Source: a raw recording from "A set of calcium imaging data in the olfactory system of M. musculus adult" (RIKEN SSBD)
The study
In vivo two-photon GCaMP imaging of sensory neuron cell bodies, their axon terminals in glomeruli, and mitral/tufted (M/T) cells, comparing activity during nasal airflow and during odors at several dilutions.

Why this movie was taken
It is one trial of a concentration series that also includes benzaldehyde-containing mixtures, other dilutions and blanks. A living, tracheotomized adult mouse receives artificial sniffing, one cycle per 0.6 s (inferred). Odor: a mixture containing valeraldehyde, 1:900 (inferred from the file label; proportions unknown). GCaMP3, brighter when calcium rises, is in M/T cells (dendrites in glomeruli, inferred). Both panels show the same 509 x 24 µm strip, 0.66 µm per pixel, enlarged 3x. Top: fluorescence in gray, fixed contrast, lightly smoothed. Bottom: dF/F against the mean of 48-53 s, 4 µm blur: black no change, red +30%, yellow +80%, white +150% or more, blue -25%, cyan -50%. Frames are 0.106 s apart, each the mean of 3 scans, covering 48.0-69.8 s of a 73 s recording. Odor onset is not recorded; about 55 s is inferred from sampled trials of the series, and offset is unknown. There is no motion or bleaching correction, detector offset is not subtracted, and no breathing trace exists. Nobody chose this trial for what it shows; it may be uneventful.

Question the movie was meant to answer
Does calcium in M/T dendrites change around the time of this odor mixture at this dilution, and if so where along the strip, when, and in which direction?

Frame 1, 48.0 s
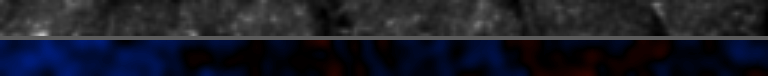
Mitral and tufted cells, the olfactory bulb's output neurons, send apical dendrites into glomeruli, where axons of sensory neurons expressing the same receptor converge. Those axons release glutamate, which depolarizes the dendrites and lets calcium in, so GCaMP3 brightens. Periglomerular and granule cell inhibition can push firing below its resting rate, so calcium can also fall. Mouse glomeruli are typically 50-100 µm wide, so this 509 µm strip probably crosses several. The finely textured neuropil fits packed dendrites, and the narrow dim gaps may be glomerular borders or blood vessels.

Artificial sniffing drives air through the nose every 0.6 s, and in other work airflow alone can excite some sensory neurons. The valeraldehyde-containing mixture should add receptor-specific input, so the experiment asks which glomeruli gain calcium, which lose it, and when.

For now the dendrites are at rest, about 7 s before the inferred odor onset. GCaMP3 is modestly below its baseline mean across roughly the first 120 µm at one end, and barely above it in a patch about two-thirds of the way along. Because this frame lies inside the baseline window, these differences could be a sniff-cycle phase, spontaneous activity, slight motion or noise; one frame cannot separate them.

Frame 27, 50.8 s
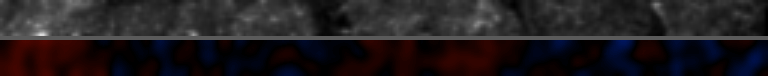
The M/T dendrites are still in their pre-odor state, but their resting calcium already follows a regular rhythm of about 0.6 s, matching the inferred artificial sniff cycle. In the first 60 µm, GCaMP3 swings about 8% above and below its mean every cycle, high near 48.2, 48.9, 49.5, 50.0 and 50.7 s and low in between, so the deficit in the opening frame was one low phase rather than lasting suppression. Swings are smaller farther along, and they are staggered: the stretch from about 70 to 205 µm and the far end peak just under 0.1 s before the first end, and the 345-430 µm stretch about 0.2 s before it.

Airflow alone could drive this. In other work, breathing-locked activity arises largely from sensory neurons sensing air pressure (PMC8007577), and GCaMP3 in M/T dendrites carries a breathing rhythm before any odor (PMC4429559). The tissue texture stays in place and each patch brightens or dims as a whole, which argues against sideways movement; small depth pulsation remains possible without a breathing trace.

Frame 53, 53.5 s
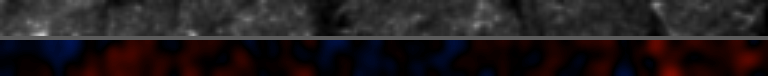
The M/T dendrites keep the same resting rhythm, still without odor input. GCaMP3 in the first 60 µm is low near 51.6, 52.2, 52.8 and 53.4 s and high midway between, each time by about 8%, and its neighbor at about 70-110 µm keeps its small lead. The dimming along most of the strip at 52.1-52.2 s is an ordinary trough of this cycle, back above the mean by 52.4 s, so it needs no separate inhibitory event.

The 115-210 µm stretch reaches about +8-9% at 51.8 and 53.0 s, above its usual swing, so the drive or the tissue's movement varies somewhat from sniff to sniff. Because every region already rises and falls within 0.6 s, an odor response has to exceed these swings or outlast a cycle. Nothing does so yet.

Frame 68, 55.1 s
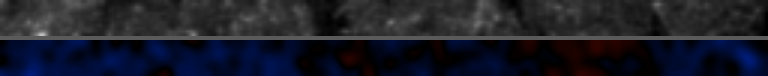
The M/T dendrites still show no odor response, only their resting rhythm. GCaMP3 in the first 60 µm is high at 53.7, 54.3 and 54.9 s and low at 54.0, 54.6 and 55.1 s, keeping the inferred 0.6 s sniff cycle. Part of the middle stretch swings with it, while the 345-430 µm stretch moves almost oppositely, peaking about 0.2 s earlier. Airflow-driven input could do this, since in other work sensory input and M/T cells lock to different sniff phases even without odor (PMC7378796).

The falls take about 0.3 s, which GCaMP3 can follow, given a reported decay constant near 150 ms from high calcium (PMC4429559), so speed alone does not point to movement. Pulsation from sniffing or the mouse's own breathing could still add to the swings. A nearly strip-wide high at 54.8 s gives way at 55.1 s to a low over the first 200 µm and the far end. Around the inferred onset, that is the expected trough and not evidence of odor-driven inhibition.

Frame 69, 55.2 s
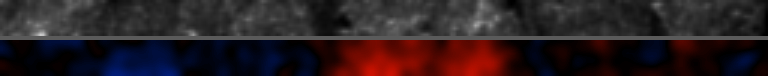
The M/T dendrites between the two dim gaps, about 210 to 335 µm along the strip, abruptly gain calcium, probably as odor-driven sensory input begins. Within one frame, about 0.1 s, GCaMP3 there goes from near baseline to roughly +15% on average and +20% at two peaks about 55-70 µm apart, two to three times its largest earlier swing. The rise largely stops at the gaps, as expected if one or two neighboring glomeruli receive receptor-specific glutamate release; the peaks could be two glomeruli or two dendritic clusters within one. The timing matches the inferred onset, and the fine texture brightens in place, so a sideways shift is unlikely.

The stretch from about 70 to 110 µm dims slightly further, although its resting rhythm should be carrying it upward by now, while the first 60 µm returns toward baseline on schedule. Lateral inhibition or lost airflow input could hold it down, but one frame is too short to tell. A strong airflow-driven sniff also remains possible until the middle rise persists or repeats.

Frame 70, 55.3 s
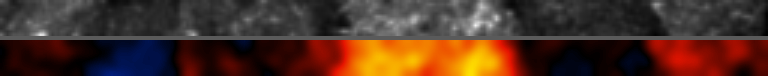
The M/T dendrites between the two dim gaps are in the steep phase of their response, as strong excitatory input, probably odor-driven, keeps adding calcium faster than it is cleared. GCaMP3 there jumps in one frame from about +15% to +55% on average, with its peaks near +80%, well beyond any pre-odor swing, so an ordinary airflow-driven sniff is now less likely. Both peaks climb together and the dip between them fills in, so they share timing, but that does not settle whether they are one glomerulus or two.

A second group responds more weakly and about 0.1 s later: dendrites from about 430 µm to the far end jump from near baseline to roughly +20%. Lower receptor affinity could explain the lag. The 345-430 µm stretch between the groups stays near baseline, arguing against a strip-wide depth shift.

Dendrites at about 60-115 µm stay modestly below baseline just when their resting rhythm should bring a high, while both neighbors rise slightly. That fits local inhibition or withdrawn airflow input, though less than a cycle has been missed.

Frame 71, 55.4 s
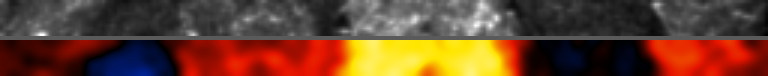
A third group of M/T dendrites, from about 115 to 210 µm, now joins the response, probably because the odor's weaker sensory input there takes longer to drive the cells. GCaMP3 in this group jumps from just above baseline to about +25-35% in one frame, some 0.2 s after the middle group started and 0.1 s after the far end. Several local peaks lie well away from the bright middle group, so scattered light from it cannot explain the whole rise. Lower-affinity receptors fit the order, but slow GCaMP3 also makes weak responses visible later.

The middle group still gains calcium, reaching about +80-100%, with its earlier-lagging parts catching up; the far end climbs to about +35%.

Dendrites at about 60-115 µm stay below baseline, with a sharp border against the newly rising group. That strengthens the case for glomerulus-specific inhibition over tissue movement, yet 0.3 s is still within one sniff cycle.

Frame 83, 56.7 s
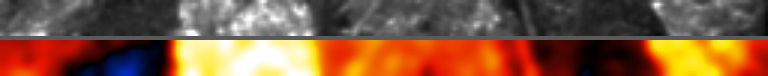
The M/T dendrites have moved from shared excitation to diverging responses. The middle group peaks at about +120% at 55.8 s, then falls to roughly +45%, while the 115-210 µm group climbs to about +130% by 56.0 s and +140% by 56.6 s. Because this late group is now the strongest, my earlier weak-input explanation looks wrong; its drive probably builds more slowly. The far end holds near +55-70%, so the middle group's decline is local. In other work the most sensitive glomerulus can lose glutamate input over successive sniffs while weaker ones gain it (PMC8059884), so sensory adaptation is a good candidate beside feedback inhibition.

The late group dips to about +100% at 56.3 s and recovers within one sniff; the first 60 µm peaks near +40% during that dip.

Dendrites at about 60-110 µm stay low, near -10% in their darkest part, for some two cycles. They also lose the swing that took them up to about +10% each sniff before odor. Staying flat at their resting trough suggests that sniff-driven excitation is blocked, by inhibition or by lost sensory input. The 345-430 µm stretch barely responds, but a thin process crossing its near edge gains about +30%, probably a single neurite of an odor-activated cell.

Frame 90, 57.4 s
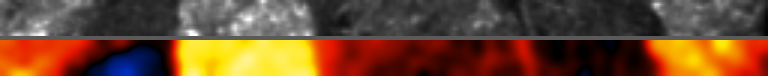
The M/T dendrites keep responding, but the groups now divide into sustained, sniff-paced and fading activity. In the 115-210 µm group, GCaMP3 dips from about +140% to +95% at 56.9 s, recovers to +135% by 57.1-57.2 s and falls to about +95% at 57.4 s, so with the dip at 56.3 s it follows the 0.6 s cycle. The first 60 µm peaks at those low points, near +45% at 56.9 s. Its peaks now come about 0.25 s later in the cycle than at rest, while the 115-210 µm group keeps its resting phase. Odor input can retime one glomerulus this way; a pulsation at the same sniff rate should not shift one region alone. The swings also far exceed those at rest, and GCaMP3 can follow 0.3 s falls, so most of this rhythm is probably neural.

The middle group falls unevenly from about +45% to +15%, while the far end stays near +55-70%. That supports glomerulus-specific adaptation or feedback inhibition over odor offset.

Dendrites at about 60-105 µm remain near -10 to -15% in their darkest part through both phases of their neighbors' swings, which strengthens the case for lasting suppression, but cannot separate inhibition from lost excitation.

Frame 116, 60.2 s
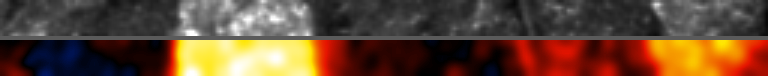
The M/T dendrites settle into a smaller set of active groups, so the odor is probably still driving some glomeruli while adaptation or feedback inhibition silences others. The 115-210 µm group stays strong and sniff-paced, with peaks of about +115-135% and lows of +70-95% every 0.6 s; its low at 59.2 s is one of these troughs, and the level only drifts down slowly. The far end drifts from near +65% to about +55%. The middle group, first to respond, is back at baseline from about 58 s, and dips just below it only at sniff lows.

The 345-430 µm stretch, which barely responded before, rises slowly to about +15% on average and +20-30% in its center, suggesting delayed drive or release from inhibition. This rise beside the faded middle group argues against simple bleaching.

The first 60 µm loses excitation stepwise, its sniff peaks shrinking from about +40% to +15%. Its suppressed neighbor at 60-105 µm stays flat and low until about 60 s, when a swing briefly brings it near baseline, so the block on its sniff-driven excitation may be starting to weaken although the strong group remains active.

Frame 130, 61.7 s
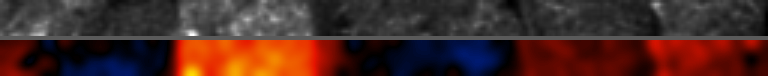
The M/T dendrites in the two strongest groups lose calcium together, probably because odor drive ends or weakens. In the 115-210 µm group, sniff peaks hold at about +110-115% until 60.7 s, reach +90% at 61.3 s, then GCaMP3 collapses to about +45% by 61.7 s, well below the earlier lows near +70%. The far end holds near +50% until 61.2 s and falls to about +15% by 61.7 s without rebounding. The thin process near 345 µm fades with them. Earlier declines were staggered, so this joint drop makes odor offset more likely, though adaptation is possible.

The 345-430 µm stretch does not join: it stays near +10-17%, arguing against strip-wide dimming. The middle group repeatedly dips just below baseline at sniff lows.

The first 60 µm keeps losing its small peaks. In contrast, the 60-110 µm stretch regains a sniff rhythm, rising to about baseline at 60.7 and 61.3 s between lows near -10%, as if the block on its airflow-driven input were lifting gradually.

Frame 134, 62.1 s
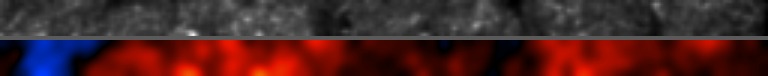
The M/T dendrites at about 60-115 µm, low through most of the response, now rise well above baseline, probably as odor-driven suppression lifts. GCaMP3 there goes from slightly below baseline at 61.8 s to about +15% at 61.9 s and +20-25% at 62.0 s, then slips to about +15-20%. The peak falls where the resting sniff rhythm would place it but is about twice as high, so returning airflow-driven input, boosted by rebound, fits; a delayed excitatory input could do the same.

The 115-210 µm group keeps falling, from about +45% to +20%, missing the high that its sniff rhythm predicted near 62.0 s. This strengthens the case for odor offset, without proving it.

The first 60 µm drops to about -10%, and to -20% in its inner part. The middle group rises just above baseline and the 345-430 µm stretch reaches about +20%, while the far end slips to about +10%. These mixed directions argue against a uniform depth shift.

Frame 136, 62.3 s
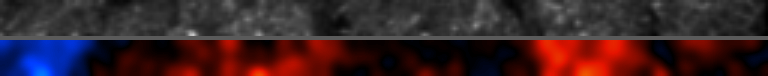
The M/T dendrites at about 60-115 µm come down from their rise, on the schedule of a sniff cycle. GCaMP3 there falls from about +15% to +8% at 62.2 s and near baseline at 62.3 s, about 0.3 s after its peak, where the resting rhythm also has its low. The fall is therefore a sniff low and does not by itself show that the new excitation has ended; the next high, due near 62.5-62.6 s, will tell.

The first 60 µm deepens its dip to about -15%, with the low spreading to the strip's edge and reaching roughly -25 to -30% in its inner part. This is nearly twice its resting trough, so inhibition or loss of airflow-driven input probably adds to the sniff low.

The 115-210 µm group sinks patchily to about +15%, and the far end to nearly baseline, continuing the probable odor-off decay. Dendrites at about 355-430 µm instead rise to about +25%. Their opposition to the first end is the resting phase relation and argues against strip-wide dimming.

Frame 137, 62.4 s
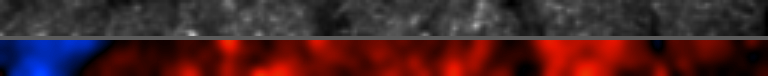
The M/T dendrites of the middle group, at about 210-335 µm, regain a little calcium, possibly because a sniff reaches them as adaptation or odor-evoked inhibition eases. GCaMP3 there goes from near baseline to roughly +15% in one frame, with a patch near 300 µm at about +25-30%. Its fine structures brighten in place, so a sideways shift is unlikely. The rise starts at the upswing of its resting sniff rhythm but is already twice as large as any pre-odor swing, and similar in size to the first frame of its odor response; one frame cannot show whether it will last.

The 60-115 µm stretch and the far end edge up to about +5-7%, and the 115-210 µm group's decline pauses near +15%, as the same sniff phase would predict.

The first 60 µm stays low at about -13%, and -25 to -30% in its inner part, while the 355-430 µm stretch holds above +20%.

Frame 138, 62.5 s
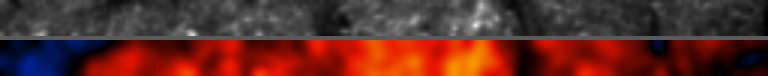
The M/T dendrites of the middle group, at about 210-335 µm, mount a second excitation. GCaMP3 there climbs from about +15% to +40% in one frame, with peaks of +50-60% near 255 and 310 µm, far beyond any pre-odor swing. This two-peaked layout, largely bounded by the dim gaps, resembles the 55.2 s onset, so the same dendrites are probably being driven again. A post-inhibitory rebound near odor offset would fit, as would renewed sensory input once adaptation eases. The far end stays patchy near baseline instead of joining as it did at onset, which argues against a new odor pulse.

Dendrites at about 60-210 µm also rise, to roughly +20%. For the 60-115 µm stretch this is a second high one sniff after the first, so its excitation is repeating and was not a single event. The first 60 µm recovers to about -5%. The 355-430 µm stretch slips to about +20%, arguing against a uniform depth shift.

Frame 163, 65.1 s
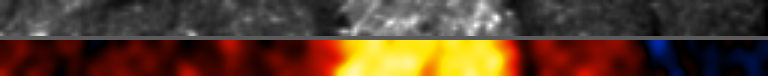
The M/T dendrites of the middle group build a second response almost as strong as their first, so a short post-inhibitory rebound now looks insufficient. GCaMP3 there steps up with each sniff, peaking at about +55% at 62.6 s, +95% at 63.2 s and +105% at 63.9 and 64.4 s, and still +100% at 65.0 s. Between peaks it falls to about +35-70% every 0.6 s.

Holding calcium high for about 2 s, renewed at each sniff, probably takes sniff-carried sensory input. If the odor has ended, this early-responding and perhaps most sensitive group could be driven by lingering odor once strong-odor inhibition or adaptation lifts. A fresh pulse of the same mixture is less likely: the far end sits near baseline, and the 115-210 µm group falls to about +15%. Relative to its brightness the middle group swings about three times as much as at rest, so pulsation alone is a poor explanation.

The 60-110 µm stretch now peaks near +20% at every sniff, so its release from suppression lasts. It mostly resembles the return of airflow drive, since a blank trial of the series reaches about +15% there by this time. The first 60 µm also resumes its rhythm.

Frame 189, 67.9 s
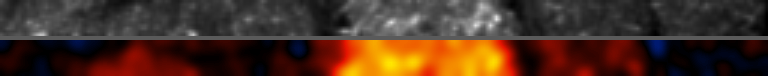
The M/T dendrites of the middle group keep their second response for more than 5 s, longer than their first, so input to them probably continues while their neighbors return to rest. GCaMP3 there still swings every sniff, but the peaks decline steadily from about +90% at 65.7 s to +75% at 67.5 s and the lows from about +55% to +40%, so the drive is slowly weakening. A sniff-paced, fading response fits odor lingering in the nose and clearing around a sensitive glomerulus; prolonged network excitation after inhibition is an alternative.

At 66.5 s, as at every sniff low, the first 60 µm and the far end dip by a few percent, while the 345-430 µm stretch rises to about +20%. The first end's swings are no larger than before odor, so they probably reflect airflow input or slight tissue pulsation again.

The 115-210 µm group settles near baseline, consistent with its odor drive having ended. The 60-110 µm stretch keeps its sniff peaks, shrinking toward +12%.

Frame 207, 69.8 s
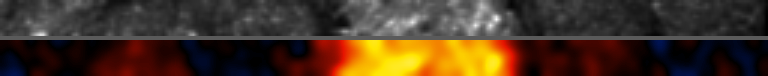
The middle group's M/T dendrites hold their second response to the end of the movie, more than 7 s after it began, though it keeps weakening slowly. GCaMP3 there averages about +55% per sniff, with peaks near +70-75%, down from an average near +85% around 64 s; bleaching is unlikely because the neighbors stay level.

A sniff rhythm rides on this decline: the group dips at 68.3, 68.9 and 69.6 s, to about +35-40%, and recovers each time. The first 60 µm dips with it, while the 345-430 µm stretch brightens. The same dendrites swung only about 3% around their mean before odor, so movement of the same size would produce perhaps 5% now, against the roughly 17% seen. The 0.3 s falls are also within GCaMP3's reach. Sniff-timed input is therefore the better explanation, with a minor share possible from pulsation.

The 115-210 µm group and far end stay near rest, so the lasting excitation remains glomerulus-specific. Lingering odor that each sniff carries past the receptors would fit, but its cause is unresolved without an offset time.

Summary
Mitral/tufted (M/T) dendrites receive receptor-specific sensory glutamate within glomeruli, while local interneurons and sniff timing shape their calcium. Until 55.1 s, GCaMP3 showed only a regular 0.6 s rhythm of up to about 10%, also present in a blank trial. The middle group (210-335 µm) then rose at 55.2 s, the far end (beyond 430 µm) at 55.3 s and the 115-210 µm group at 55.4 s.

The groups soon diverged. The middle group peaked near +120% at 55.8 s and was back at baseline by about 58 s, probably through adaptation or feedback inhibition. The 115-210 µm group swung with each sniff between about +70 and +140% until 61.3 s, and the far end held near +50-70%. Dendrites at 60-110 µm lost their sniff rhythm and stayed low until about 60 s, while the 345-430 µm stretch rose late and weakly.

The 115-210 µm group and far end dropped together at about 61.3-62 s, probably reflecting odor offset; other odor trials of the series also change near 61.5-62.5 s. From 62.4 s the middle group rose again, peaked near +105% at 63.9 s, then declined slowly, still peaking near +70% at each sniff at the end.

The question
Calcium clearly changes, and both place and direction are readable. It rises at 210-335 µm (55.2 s), beyond 430 µm (55.3 s) and at 115-210 µm (55.4 s, strong until 61.3 s). It falls to about -10 to -15% in part of the 60-110 µm stretch from about 55.2 to 60 s. A second rise at 210-335 µm runs from 62.4 s to the end (69.8 s). The sharp borders and opposite directions argue against strip-wide movement or bleaching.

A blank trial of the same strip shows only the rhythm and slow drifts, mostly within about 10% and with sniff peaks up to about 20% at the first end, so the large responses are very probably odor-driven. Onset is inferred, offset is unknown, and single trials cannot identify the component responsible or establish dilution dependence.

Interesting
1. The middle group responds first, falls silent, then reactivates as its neighbors decline. Lingering odor could drive a sensitive glomerulus once inhibition or adaptation lifts; in other work sensitive glomeruli adapt more at high concentration (PMC8059884). In one stronger 1:100 trial it fell below baseline and had not clearly returned by the end, while the 115-210 µm group stayed active, as lingering odor would predict. Prolonged network excitation is an alternative. The pattern is certain, the cause unresolved. Repeated trials with measured odor timing and sensory-terminal imaging could separate them.

2. The 60-110 µm dendrites lose both calcium and sniff rhythm beside strongly excited ones. The rhythm begins to return near 60 s and from 61.9 s peaks near +20% at each sniff, only slightly above the blank. The decrease could be glomerulus-specific inhibition or withdrawn airflow-driven excitation; in other work M/T calcium suppression is nearly always matched by reduced glutamate input (PMC8059884), which favors the second. I am confident of the decrease and recovery, less so of any rebound. Blocking GABA receptors locally, and omitting airflow, would test these explanations.

3. Odor changes the size and timing of the sniff rhythm. Swings relative to brightness nearly triple in the 115-210 µm group during its response and triple in the middle group during its second one, and the first 60 µm peaks about 0.25 s later in the cycle during odor while the 115-210 µm group keeps its phase. Pulsation should do neither, so these changes are probably neural; the small resting swings could still include movement. A breathing trace, a calcium-independent marker and changed sniff frequency would test it.

